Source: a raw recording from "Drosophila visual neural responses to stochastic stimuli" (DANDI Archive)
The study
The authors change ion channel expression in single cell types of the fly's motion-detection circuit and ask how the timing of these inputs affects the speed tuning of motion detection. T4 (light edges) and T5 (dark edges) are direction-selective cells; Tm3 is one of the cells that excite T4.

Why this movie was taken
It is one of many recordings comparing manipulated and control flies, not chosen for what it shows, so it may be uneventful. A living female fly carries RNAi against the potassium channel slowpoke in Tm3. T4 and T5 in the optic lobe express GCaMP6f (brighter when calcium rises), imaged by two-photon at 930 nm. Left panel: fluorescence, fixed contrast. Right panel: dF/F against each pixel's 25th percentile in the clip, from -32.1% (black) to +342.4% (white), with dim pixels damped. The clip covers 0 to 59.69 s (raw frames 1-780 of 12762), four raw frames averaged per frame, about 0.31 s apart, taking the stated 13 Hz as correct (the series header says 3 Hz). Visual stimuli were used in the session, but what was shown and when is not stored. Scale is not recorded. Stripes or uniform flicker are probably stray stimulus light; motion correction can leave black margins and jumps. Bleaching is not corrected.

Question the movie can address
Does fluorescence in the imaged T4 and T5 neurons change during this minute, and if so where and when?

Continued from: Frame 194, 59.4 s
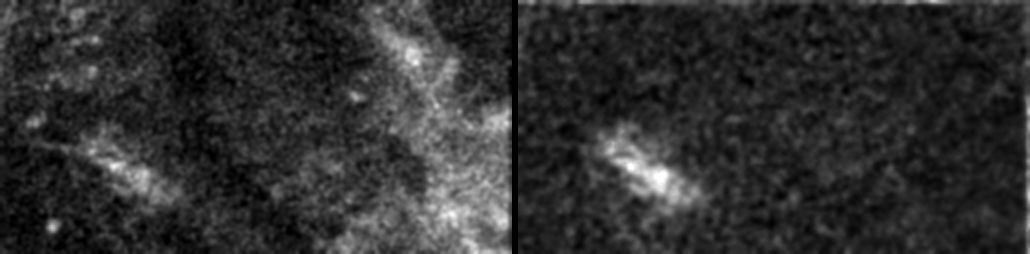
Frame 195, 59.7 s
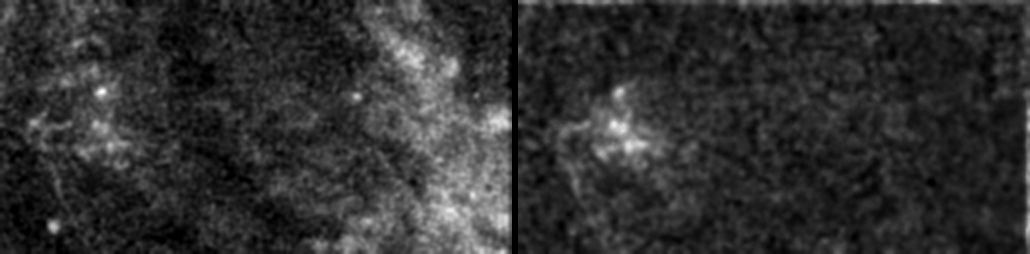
The fifth wave is still advancing along the T4/T5 strip when the clip ends. The processes active at 59.4 s fall to about a third of their dF/F within 0.3 s. Separate swellings farther along, in the direction the wave has followed since 58.8 s, now give moderate to strong dF/F, and thin, weakly raised neurites appear on the side away from the gap.

The upper swelling, the bent process and the short straight one lie where the same structures lit at 11.7 s, again 48 s earlier. Such a match over four successive steps points to the same neurons answering the same sequence. Both steady spots hold their places, so no displacement is needed. The falling signal behind the front fits calcium clearing at the pace seen earlier.

The neuropil again shows no broad rise. The clip therefore supports repeated, ordered T4/T5 responses, very probably to moving edges, although the stimulus itself is not stored. It cannot show any Tm3 knockdown effect, since control flies were not compared quantitatively.

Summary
T4 and T5 neurons compare differently delayed inputs from neighbouring points in space to detect moving light and dark edges. Tm3 helps excite T4, so losing slowpoke in Tm3 might alter T4's timing; GCaMP6f reports calcium in T4 and T5 only.

The labelled neurons stay near baseline until 10.8 s. Five brief waves follow, at about 10.8–12.9, 22.5–25.2, 33.5–36.0, 45.8–49.8 and 58.5–59.7 s; the last is cut off by the clip's end. Each sweeps along a strip of processes beside the dark gap in about 1.5 to 2 s, and also lights a small group beside the dense neuropil. The first, second and fifth run one way; the third and fourth run the opposite way in an adjacent strip closer to the gap. The dense neuropil shows no broad rise.

The background brightens and darkens evenly across all tissue, as stray stimulus light would. The first, third and fifth waves come as it brightens, the second and fourth around the times it darkens. Four other flies respond at nearly the same clip times. The waves are therefore very probably T4/T5 responses to light and dark edges moving in two opposite directions.

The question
Answered for where and when: fluorescence changes in small groups of processes along the gap edge and beside the neuropil, during those five waves. The frames at 11.1, 23.1, 33.8–35.1, 47.4 and 59.1–59.7 s show it best; 0.0 and 42.8 s show the quiet state. A profile at the neuropil's lower border also flashes between waves, at 14.5 and 18.8–21.5 s, for reasons unclear.

Calcium is the likely cause. The fifth wave repeats the first step by step, 48 s later, in the same branches; landmarks move no more during waves than between them; and the signal fades in place to about a quarter to a half in 0.3 s, quick but possible for GCaMP6f (PMC5138832). All times assume 13 Hz; at the header's 3 Hz the repeat would be about 208 s. T4 cannot be separated from T5 for certain, and no knockdown effect can be identified.

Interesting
1. The waves recur every 11–13 s and the first returns after 48 s, together with the background light. This fits a cycle of light and dark edges in two directions. The link to a shared stimulus is strong; its exact form is inferred. Test: recover the stimulus record, and compare darkness with a grey screen.

2. Opposite sweeps use adjacent strips. These may be neighbouring lobula plate layers with opposite preferred directions, as known from other work (PMC7069908, PMC5582866). The separation is clear; the layer identity is a guess. Test: present edges in four directions and trace the layers.

3. The dense neuropil stays quiet while sparse processes signal strongly. It may prefer directions not shown, hold axons or cell bodies, or hide a few active cells in its summed fluorescence. I am moderately sure of the contrast, not of the compartment's identity. Test: label T4 and T5 separately, and present all directions in knockdown and control flies.

